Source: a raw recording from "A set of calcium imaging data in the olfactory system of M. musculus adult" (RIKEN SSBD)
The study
The authors use in vivo two-photon GCaMP imaging in adult mice to compare activity during nasal airflow and during odors, in sensory neurons of the nose, their axon terminals in olfactory bulb glomeruli, and mitral/tufted cells.

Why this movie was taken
It is one of a series of short scans of the dorsal bulb in an anesthetized mouse, showing mitral/tufted cell dendrites in glomeruli with GCaMP3 (brighter when calcium rises). No odor is listed; sniff times and the type of airflow are unknown. Both panels show the same 509 x 56 µm strip, 0.66 µm per pixel. Top: gray fluorescence, fixed contrast, lightly smoothed. Bottom: dF/F after 5 µm blur: black no change, red +12%, yellow +32%, white +60% or more, blue -10%, cyan -20%. The reference is the mean of the whole movie, so red and blue mean above or below average, not excitation or inhibition from a resting baseline. 120 frames, 0.061 s apart, 0.0 to 7.3 s. No motion or bleaching correction. The recording was not chosen for what it shows and may be uneventful.

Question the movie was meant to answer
Without a listed odor, does calcium in mitral/tufted cell dendrites change over time, and if so where, and with what timing across the strip?

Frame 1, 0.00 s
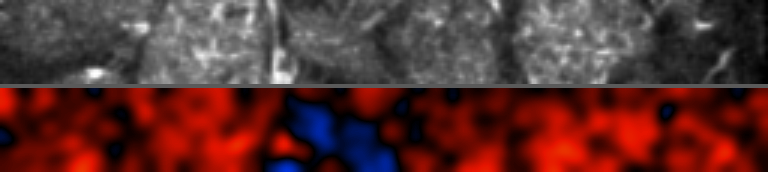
The strip crosses a row of olfactory bulb glomeruli, each a ball of neuropil where axons of sensory neurons sharing one odorant receptor release glutamate onto the apical tufts of mitral and tufted cells. GCaMP3 in those tufts reports calcium entering with synaptic input and with spikes that spread back into the dendrites. The mottled, rounded territories are intermingled tufts of sister cells. The dark gaps probably hold unlabelled periglomerular cells and vessels, and the bright streaks between tufts are probably dendrite shafts or superficial tufted cells.

Airflow alone can drive this circuit, since many sensory neurons also respond to mechanical pressure, and inhibitory interneurons help set when each glomerulus fires. The recording therefore asks whether tuft calcium fluctuates without a listed odor, and whether glomeruli do so together.

At the outset calcium appears modestly above its movie average in most tufts, strongest in the two brightest glomeruli, while the dimmer glomerulus beside the thick bright process is mostly below average. That contrast suggests glomeruli are in different phases of activity, but one frame cannot say which are rising or falling. Later bleaching could also make the start look high, though it would not readily explain the one low glomerulus.

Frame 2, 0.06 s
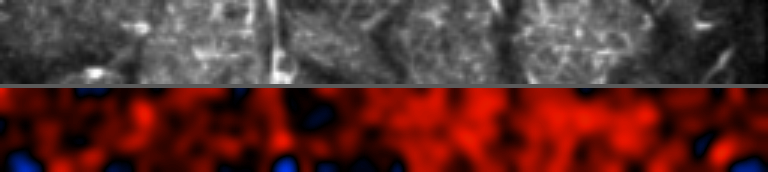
Tuft calcium already changes differently in neighbouring glomeruli, though one step cannot say whether these are synaptic events. The dimmer glomerulus beside the thick process has returned to about its movie average. Its neighbour toward the brightest glomerulus has risen from about 5 to 12% above average, while the brightest stays high. At the same time the other bright glomerulus, across the thick process, has slipped from about 9 to 4% above average.

A rise within 60 ms could be the start of a synaptic response, because glutamate release and dendritic spikes let calcium in quickly. The simultaneous fall is small enough to be calcium clearing after earlier activity: GCaMP3 fades over roughly 0.2 s in rhythmically active heart cells (PMC4630588), so losing part of a modest elevation in one frame is possible. Photon noise adds only about 2% to a whole glomerulus in one frame, and sideways movement is negligible here, but a slight change of focus remains possible.

The dim glomerulus's low may therefore have been brief rather than noise. A real response in the middle glomerulus should recur or develop over the coming frames.

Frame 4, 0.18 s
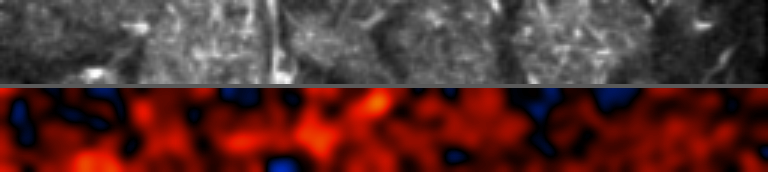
The dimmer glomerulus beside the thick process is now the best candidate for a real calcium rise. Its tufts have climbed stepwise from about their movie average to roughly 13% above it by 0.18 s, strongest in patches near the thick process and along the oblique dendrite at the opposite border. Sensory glutamate release, perhaps with back-propagating spikes, could load sister tufts with calcium over this time. With no sniff record, airflow as the trigger is a guess.

The middle and brightest glomeruli move the other way. The brightest fell over both frames, from about 10 to 2% above average; the middle one held at 0.12 s, then eased back. Such stepwise declines fit calcium being cleared after an earlier, brief input, at a pace near what GCaMP3 can follow. Slight focal movement could still add to them, as it may to the signal on the sharp-edged oblique dendrite.

Glomeruli therefore do appear to be in different phases, the middle and brightest passing their peak while the dim one is still rising.

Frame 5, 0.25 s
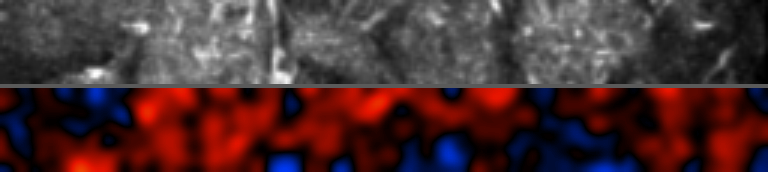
The calcium rise in the dimmer glomerulus is already fading. Its tufts lost about half of their elevation within one frame, from roughly 13 to 6% above their movie average, and the oblique dendrite at the opposite border stays most clearly raised, though weaker. The rise built over several frames and filled much of the glomerulus, which fits a brief burst of glutamate input better than noise. Its fall is quick for GCaMP3, so a small change of focus could be adding to it; the dendrite's persistence could be local calcium or a small shift of its sharp edge.

The brightest glomerulus has continued downward to about average, patchily below it, and the middle one has eased with it, while the bright glomerulus across the thick process is broadly above average. A decline across successive frames fits calcium being cleared after earlier activity, and hints that glomeruli do not change together. Focal drift could still mimic it.

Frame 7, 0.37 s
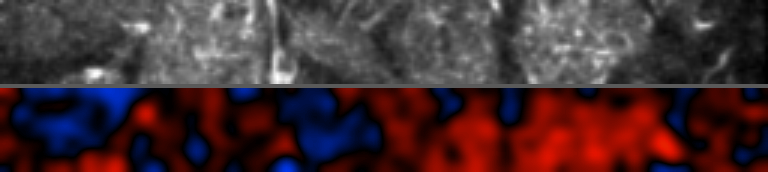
The brightest glomerulus begins a second calcium rise: its tufts climbed in two steps from about their movie average, with patches below it, to above it almost throughout, by roughly a tenth. It was equally high at the start, so high, low and high again span about 0.35 s. That is within the 2 to 4 Hz at which anesthetized rodents breathe, and bulb output neurons follow that rhythm even without odor (PMC7378796). The middle glomerulus lagged by a frame, staying mixed at 0.31 s before its lower part and the side facing the brightest glomerulus rose. Because sister tufts share the same sensory input, a breath-timed volley of glutamate could produce such a glomerulus-wide rise.

The dimmer glomerulus beside the thick process moved the opposite way, falling slightly below average, and the bright one across it eased toward average. Later input or inhibition could set them in a different phase, but slight tilting of the tissue could also give opposite changes. The dim neuropil beyond the brightest glomerulus did not rise with it, which argues against a simple field-wide brightening.

The earlier decline and this rebound fit one cycle of clearance and renewed input. One cycle does not make a rhythm; it must repeat.

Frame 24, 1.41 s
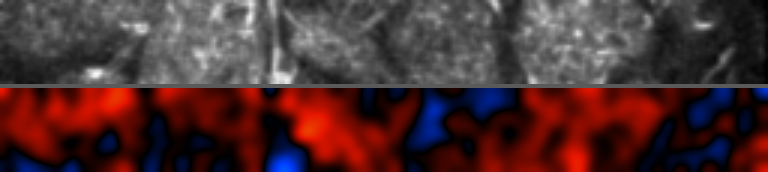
Two kinds of calcium activity now overlap: a regular rhythm, and a larger transient in two dim glomeruli. The brightest glomerulus has peaked about every 0.36 s, at 0.37, 0.74 and 1.10 s, and the middle one has risen with it or about a frame later, at 0.43, 0.74 and 1.17 s. The bright glomerulus across the thick process peaks roughly half a cycle after the middle one, at 0.61, 0.98 and 1.35 s, so its dip near 1.2 s belongs to this alternation. A repeated order at breathing rate fits breath-timed sensory input reaching each glomerulus with its own delay; in other work, inhalation-linked glutamate signals on these dendrites vary in onset and duration (PMC8059884).

The dim glomerulus beside the thick process and the one at the strip's far end, beyond the bright glomerulus, rise well above this ripple. The first climbs from about 1.04 s to 26% above average at 1.29 s; the second jumps at 1.23 s and reaches about 22%. Both are subsiding, still 11 to 13% up, at 1.41 s. Rises filling separate tufts, decaying over several frames, fit strong sensory glutamate release with spikes spreading back into the dendrites. The smaller rise at 0.18 s in the dim glomerulus may have been a weaker episode of the same kind.

Structures between glomeruli do not brighten in step, which makes movement a less likely main cause, though no sniff record confirms breathing as the drive.

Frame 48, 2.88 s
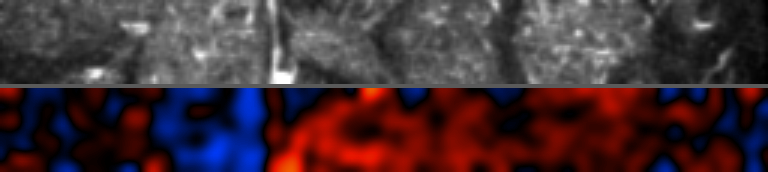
The breath-like rhythm continues while the two dim glomeruli recover. The middle glomerulus peaks at 1.53, 1.90, 2.21 and 2.52 s, the brightest with it or about a frame before, and the bright one across the thick process in between, most strongly at 2.09 s, about 15% above average. So the order across the strip is now repeating: brightest, middle, then bright. Opposite states such as 2.70 s and 2.88 s are therefore expected phases of one cycle. GCaMP3 can plausibly show this as a ripple on a standing calcium level, although slight breathing movement could add to it.

The far-end glomerulus is back to average by about 1.7 s, as calcium is cleared, and stays around or below it from 2.52 to 2.88 s. The dim glomerulus falls lower, to about 11% below average near 2.1 s, and is just rising again at 2.88 s.

Within the middle glomerulus one small spot behaves differently. It brightens abruptly at 1.53 s by about 30% and stays up through several cycles, to about 2.3 s, while the tufts around it oscillate. That fits a sustained calcium rise in one dendrite or a small cell, though a structure entering focus could look similar.

The base of the thick process, low at 1.41 s, has brightened smoothly for about a second. Slow calcium or slow drift could do this.

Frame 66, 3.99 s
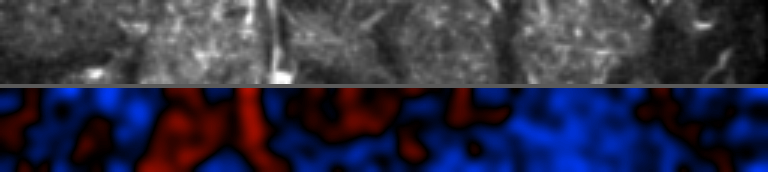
The dim glomerulus beside the thick process produces a large calcium transient. Its tufts jump from about 10% above average at 2.88 s to 31% at 2.94 s and 39% at 3.01 s, ease to about 21%, peak again near 30% at 3.31 s, and return to near average by about 3.5 to 3.6 s. The signal fills this glomerulus and stops at its borders, as expected if sister tufts share one strong glutamate input, with spikes spreading back into the dendrites. The two peaks are about one cycle of the ongoing rhythm apart, so two successive breaths may each have loaded the tufts before the first load cleared.

The bright glomerulus across the thick process stays 4 to 7% below average from 2.94 to 3.25 s, and its expected peak near 3.07 s barely appears; it recovers at 3.44 s. Inhibition driven by its active neighbour is possible, but one coincidence is weak evidence.

The middle and brightest glomeruli keep cycling, peaking together or nearly so at 3.2 and 3.56 s. Their trough at 3.74 to 3.80 s is the deepest so far, about 12 to 14% below average, and all glomeruli are low together at 3.80 s. Weaker sensory input plus slow bleaching could explain this shared lull. Afterwards the bright glomerulus is slightly raised and the middle one is near average, while the brightest stays low.

The base of the thick process remains raised until about 3.6 s, then fades to average.

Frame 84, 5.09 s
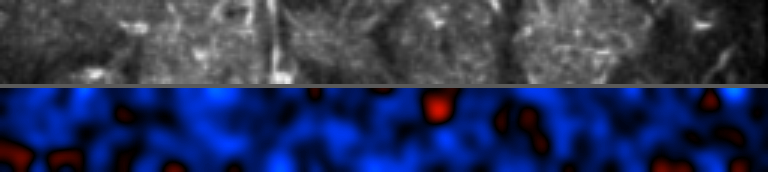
The rhythmic activity persists with its order intact, now on a lower overall signal. The brightest glomerulus peaks at about 4.23, 4.54 and 4.97 s and the middle one at 4.29, 4.60 and 4.97 s, never ahead of it; the bright one across the thick process follows in between, near 4.48 and 4.85 s. In the last cycle the middle and brightest were both low at 4.78 s, the brightest turned up first from 4.85 s, and both were raised almost throughout at 4.97 s. Breath-timed glutamate release arriving slightly earlier in one glomerulus than in its neighbour could produce this sequence. The quick fall by 5.09 s is that cycle's downstroke; it is near the limit of GCaMP3, so a little focal movement may add to it.

The dim glomerulus has only modest rises, about 11% above average at 4.36 s and 7% at 4.72 s, much smaller than its transient at 3 s, which suggests that the strength of its response varies from cycle to cycle.

At 5.09 s nearly all glomeruli are below average together, as at 3.80 s. Coinciding troughs with some bleaching would explain it. The exception is a small spot in the middle glomerulus, raised again at the site that stayed bright from 1.5 to 2.3 s. Its return while the surrounding tufts fall fits a calcium rise in one dendrite or small cell, although a shift into focus is possible.

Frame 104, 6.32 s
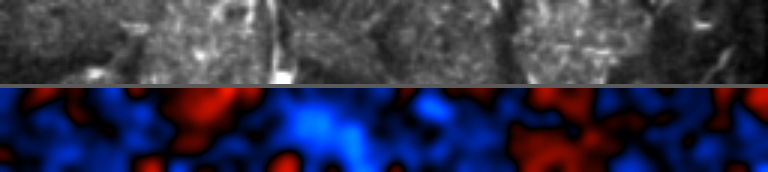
The dim glomerulus beside the thick process has entered a sustained low. Its tufts stay below their movie average in every frame from 5.15 to 6.32 s, reaching about 16% below near 5.3 s and again at 6.32 s. This lasts far longer than GCaMP3 needs to fade, so it fits weak sensory input with calcium already cleared, perhaps with periglomerular inhibition. Bleaching alone would not spare its neighbours so much. Focal drift could contribute: the adjacent base of the thick process rises steadily again from about 5.1 s.

The neighbours keep their rhythm. The brightest glomerulus peaks at about 5.34, 5.64, 6.01 and 6.32 s, and the middle one at 5.34, 5.64 and 6.07 s. The bright one across the thick process is up at 5.21, 5.58 and 6.26 s and weakly or not at all near 5.9 s. The brightest one's fall at 6.20 s and recovery by 6.32 s are one trough of this cycle, not a separate event.

The small spot in the middle glomerulus stayed roughly 20 to 30% above its average until about 5.4 s, then faded by about 5.5 s, outlasting a full cycle of the tufts around it. This is its second such episode, each lasting roughly half a second or more. A sustained discharge in one dendrite or small cell would fit, though a structure moving into focus cannot be excluded.

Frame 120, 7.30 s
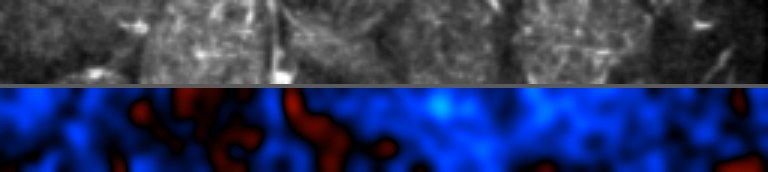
Two dim glomeruli that have been quiet show new calcium transients, at different times. The far-end glomerulus rises first, from about 2% below average at 6.32 s to 12% above it at 6.44 s, and declines until about 6.9 s, with a small second peak near 6.75 s. This is its first clear event since 1.3 s, and its fast rise and slower fall fit GCaMP3. The dim glomerulus beside the thick process does not join it: its tufts stay below average until 7.05 s, then rise to about 12% above at 7.18 s along an oblique dendritic band and have nearly faded by 7.30 s. Glutamate release onto those dendrites could raise calcium over these frames. The decline is fast and the oblique fibres also become more distinct, so a shift into focus may contribute there.

The brightest and middle glomeruli continue to cycle, with the brightest at about 6.69 and 7.05 s and the middle one a frame later each time, and the bright one across the process rises near 6.87 s while they are low. The order seen since the first second therefore survives to the end, about twenty cycles of 0.35 s. That regularity fits breathing in an anesthetized mouse, and its separate timing in each glomerulus favours neural input over tissue movement, without proving it.

The movie ends with most tufts below average, as the rhythm reaches a trough on a signal lowered somewhat by bleaching.

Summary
Olfactory bulb glomeruli relay nasal input: sensory axons sharing one receptor release glutamate onto the apical tufts of sister mitral and tufted cells, and local interneurons shape the response. GCaMP3 follows the resulting tuft calcium. Here, without a listed odor, tuft calcium shows two kinds of activity. The first is a regular rhythm of about 2.85 Hz (one cycle per 0.35 s, about twenty cycles), strongest in the middle and brightest glomeruli, where it swings roughly 10 to 13% from trough to peak. Anesthetized rodents breathe at 2 to 4 Hz, and bulb neurons lock to that rhythm without odor, partly through mechanosensation of airflow (PMC7378796). The second is larger, irregular transients in the dim glomeruli. The one beside the thick process reached 26% above average at 1.29 s and 39% at 3.01 s, with smaller rises near 0.18, 4.36 and 7.18 s and a long low from 5.1 to 7.0 s. The far-end glomerulus rose 22% near 1.29 s and 12% at 6.44 s. A small spot in the middle glomerulus stayed bright at 1.5–2.3 s and again at about 5.0–5.5 s. Slow decline in several glomeruli probably includes bleaching.

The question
Yes, the signal changes over time, and the timing differs between glomeruli in a repeatable way. On average the brightest glomerulus leads each cycle, the middle one follows by about 50 ms and was never clearly ahead, the dim one peaks about 0.11 s after the brightest, and the bright one across the thick process about 0.22 s after it, so it often looks opposite to the middle one. Phase is nearly uniform inside a glomerulus and changes at its borders, and bright structures between glomeruli do not share the rhythm. Two other strips from the same dataset also show a rhythm near 2.8 Hz concentrated in particular regions. Sideways movement stays within about 0.3 µm. This favours neural calcium over movement as the main source, but slight axial movement is not excluded. With no sniff record, breathing is inferred and the airflow route is not tested here.

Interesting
1. Each glomerulus keeps its own delay within the cycle. Inhalation-linked glutamate signals on these dendrites vary in onset latency and duration in other work (PMC8059884), so the delays could be set by sensory input, with inhibition adding to them. Moderate confidence. Record breathing, then block the nostril: the rhythm should vanish if airflow drives it.

2. The dim glomerulus responds strongly in only a few of about twenty cycles, and its largest event has two peaks 0.31 s apart, close to one cycle. Two successive breaths could have added calcium before the first load cleared, perhaps when tufted cells were already near burst threshold. Low to moderate confidence. Pair GCaMP with a calcium-insensitive red marker in the same tufts, aligned to respiration.

3. While the dim glomerulus was most active, at 2.94–3.25 s, the bright one stayed low and nearly missed a peak. Inhibition between glomeruli could do this, but strong lateral inhibition was scarce when mapped, coming from about 5% of surrounding sites (PMC6367436), and this happened once. Low confidence. Collect many such events, then test whether locally blocking GABA receptors restores the missing peak.

